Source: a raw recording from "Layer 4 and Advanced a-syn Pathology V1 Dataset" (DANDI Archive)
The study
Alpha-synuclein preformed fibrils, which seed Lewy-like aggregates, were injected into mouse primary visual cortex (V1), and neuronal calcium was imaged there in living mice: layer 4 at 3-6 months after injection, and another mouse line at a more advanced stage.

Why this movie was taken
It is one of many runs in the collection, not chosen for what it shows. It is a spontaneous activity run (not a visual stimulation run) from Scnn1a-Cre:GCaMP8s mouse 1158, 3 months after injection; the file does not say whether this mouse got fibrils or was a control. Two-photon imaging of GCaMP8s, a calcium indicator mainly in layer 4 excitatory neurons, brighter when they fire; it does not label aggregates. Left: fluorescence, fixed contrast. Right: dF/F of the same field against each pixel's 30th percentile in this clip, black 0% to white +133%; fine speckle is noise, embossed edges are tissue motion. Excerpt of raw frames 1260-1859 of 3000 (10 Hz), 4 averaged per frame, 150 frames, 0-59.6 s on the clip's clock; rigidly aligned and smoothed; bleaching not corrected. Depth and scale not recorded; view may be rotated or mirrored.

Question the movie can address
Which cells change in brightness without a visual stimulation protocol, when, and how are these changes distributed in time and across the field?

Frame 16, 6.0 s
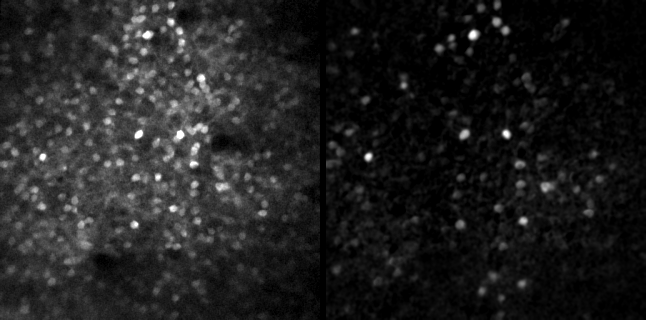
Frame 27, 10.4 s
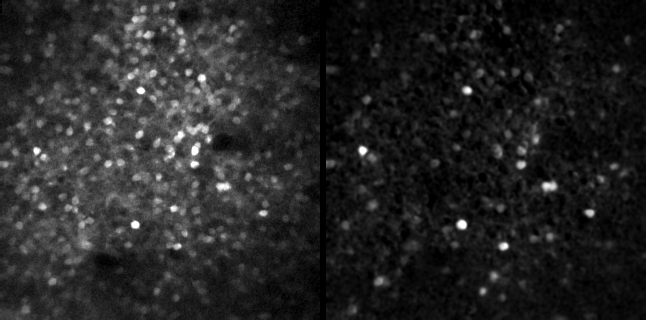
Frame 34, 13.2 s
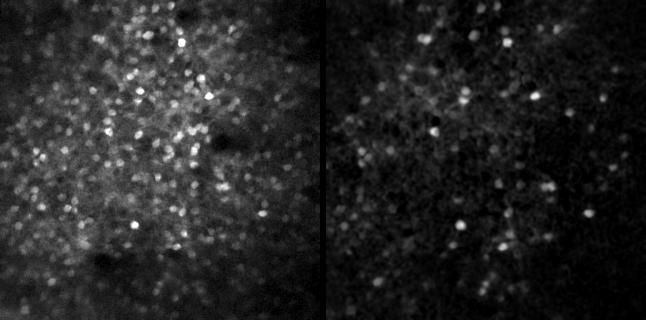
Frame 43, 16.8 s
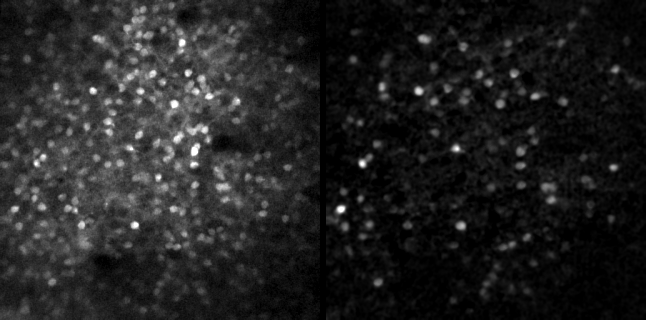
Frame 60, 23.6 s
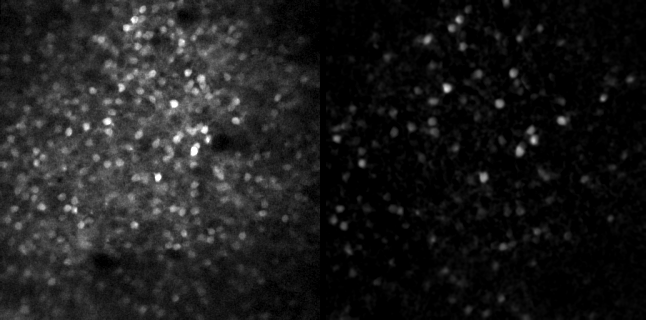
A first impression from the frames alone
A three-cell constellation that plateaued at about 2.4-6.8 s appears to return together at about 39.6-42.8 s. Matched by eye, the three somata holding plateaus at 3.2-6.0 s sit at the same positions as somata bright together at 42.0-42.8 s. The central and vessel-side cells are co-active from 39.6-40.8 s. The upper one matches the ring-shaped recruit of 38.8 s, which fades and returns by 42.4 s. The notes treated these as separate recruitments and stressed turnover. A distributed group returning after roughly 30 s would suggest a stable ensemble beneath the changing membership, and would argue against slow focus drift as the cause of turnover. Two occurrences may be chance.

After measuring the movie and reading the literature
Same three neurons light up together twice
Three neurons in a mouse's visual cortex brightened together twice, half a minute apart; this trio alone could be chance, but across the field cells that were active together early in the minute tended, weakly, to be active together again later.

First, what failed or could not be run. This trio cannot be shown to be special: trios chosen from time-shifted data always include one with as much overlap, and 6.2% of activity-matched trios do as well in the second half. The full 3000 raw frames, behaviour and axial motion were unavailable, and the mouse's other opened runs show a different field.

What is seen: 3 of 3 cells return. Upper, central and vessel-side somata are co-active at 1.6-12.4 s and again at 39.2-40.4 and 41.6-44.8 s, with unsaturated footprints matching at 0.90-0.94. The return is looser than described: the upper cell is weaker and two-humped, the central cell starts about 1.2 s late, and the vessel-side cell flares without the others at 33.6-36 s.

Is there anything stable beneath the turnover? A plain count of trios sharing two separated bouts says no: 11,968 against 11,533 in shifted data, and likewise in the other two testable movies. That test proved insensitive. A direct one asks whether pairs co-active early are co-active late, with a 12 s gap and cells exchanged only for others of similar activity and position. They are, weakly, in 3 of 3 testable spontaneous movies from two mice: r 0.155, 0.171 and 0.130, all above the null. Removing trend, neuropil, population mean and shifts leaves 0.175, 0.140 and 0.128; removing components of inactive regions too leaves 0.141, 0.049 and 0.091. In the main movie, 192 of 8,721 early trios recur against 44 expected after the first correction. These tests were exploratory and followed the negative ones.

So the reader's general suspicion gains support, while the chosen trio adds little: its own correlation falls to 0.19 and 0.26 under the strictest correction, and its followers in episode one do not predict those in episode two beyond chance. Cause is untested. Shared arousal, movement or input could recruit the same cells; neuropil peaks adjoin both onsets, though others do nothing. Wiring was not measured.

Could processing make it? Rigid alignment, smoothing and four-frame averaging blur onsets but cannot create a return after 30 s; the fixed display range flattens peaks. A one-minute excerpt offers only two episodes. Focus return is unlikely, though my proxy is coarse.

Nearest opened paper: PMC8376248, stable ensembles in layer 2/3 of visual cortex over weeks. What remains is a weak case in mainly layer 4 cells within a minute. Treatment is unstated, so nothing here bears on synuclein.

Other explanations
1. This trio is chance overlap picked by eye, even though the field has structure (about 33%). For: every item under 'against' above; each cell is on 36-41% of the time. Against: uncorrected shift p 0.001-0.011; strongly co-active trios do tend to recur (13 of 28).

2. A stable, locally wired ensemble (about 12%). For: trio pairwise r 0.70-0.80; 12 further cells follow it above 0.7 (shift null 0-6); field-wide recurrence survives beyond 60 px. Against: staggered second onset and V alone; the trio's correlations shrink with inactive-region components removed. Wiring was not measured.

3. Motion, focus or brightness artefact shared by cells (about 5%). For: inactive-region components reduce the field effect, most in rec_16238983 (0.140 to 0.049); the blur test shows my focus proxy is insensitive below about 1.5 px; axial motion cannot be corrected here. Against: whole-soma unsaturated footprints; static texture in episode 2 resembles the intervening frames (0.969) more than episode 1 (0.959); the effect remains after regression in 3 of 3 movies.

On shared state: neuropil peaks at frames 3 and 100 lie next to both onsets, but those at 51, 57, 62, 78 and 132 bring no joint trio activity. No behaviour was available. Saturation flattens tops but cannot create a return.

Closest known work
PMC8376248 (passages opened), nearest: ensembles in spontaneous and evoked mouse visual cortex activity, tested with circular-shift surrogates; stable ensembles exceed shuffled data. Same: region, method, question. Different: layer 2/3, whole sessions over weeks. Left as new: at most a weak version in mainly layer 4 cells within one minute, 3 movies, 2 mice.

PMC8643497 (passages opened): striatal fibrils raise layer 2/3 somatosensory correlations during whisking, not during stationary epochs. Different region, layer and stage; recurrence of trios not seen in the passages read.

PMC4338011 (abstract only): V1 ensemble patterns; spontaneous correlations rise under isoflurane.

PMC6737089 (abstract only): avalanches in auditory L4 and L2/3.

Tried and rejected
My earlier conclusion that recurrence was not above chance rested on counting twice-co-active trios. That count is insensitive: 10 perfect members implanted among 110 stayed inside its null. It was replaced by label permutation, which found 8 implanted cells of 195 (median p 0.01, its floor) but not 3 (p 0.13). Splitting at frame 75 lets bouts straddle the boundary, so the gapped split is the one relied on. Overlap of the two epochs against shifts (22 vs 8) was dropped because both epochs hold more active cells; the hypergeometric version gives 23 vs 14.7 (p=0.005), but for a hand-picked pair of epochs at the 95th percentile of window pairs. Recurring trios with r>0.7 in both halves were not raised in the other two movies (p=0.13, 0.26). Frame-difference correlations were not used as evidence: in rec_16238983 their null is itself shifted to 0.11-0.23, as shared frame artefacts would do.

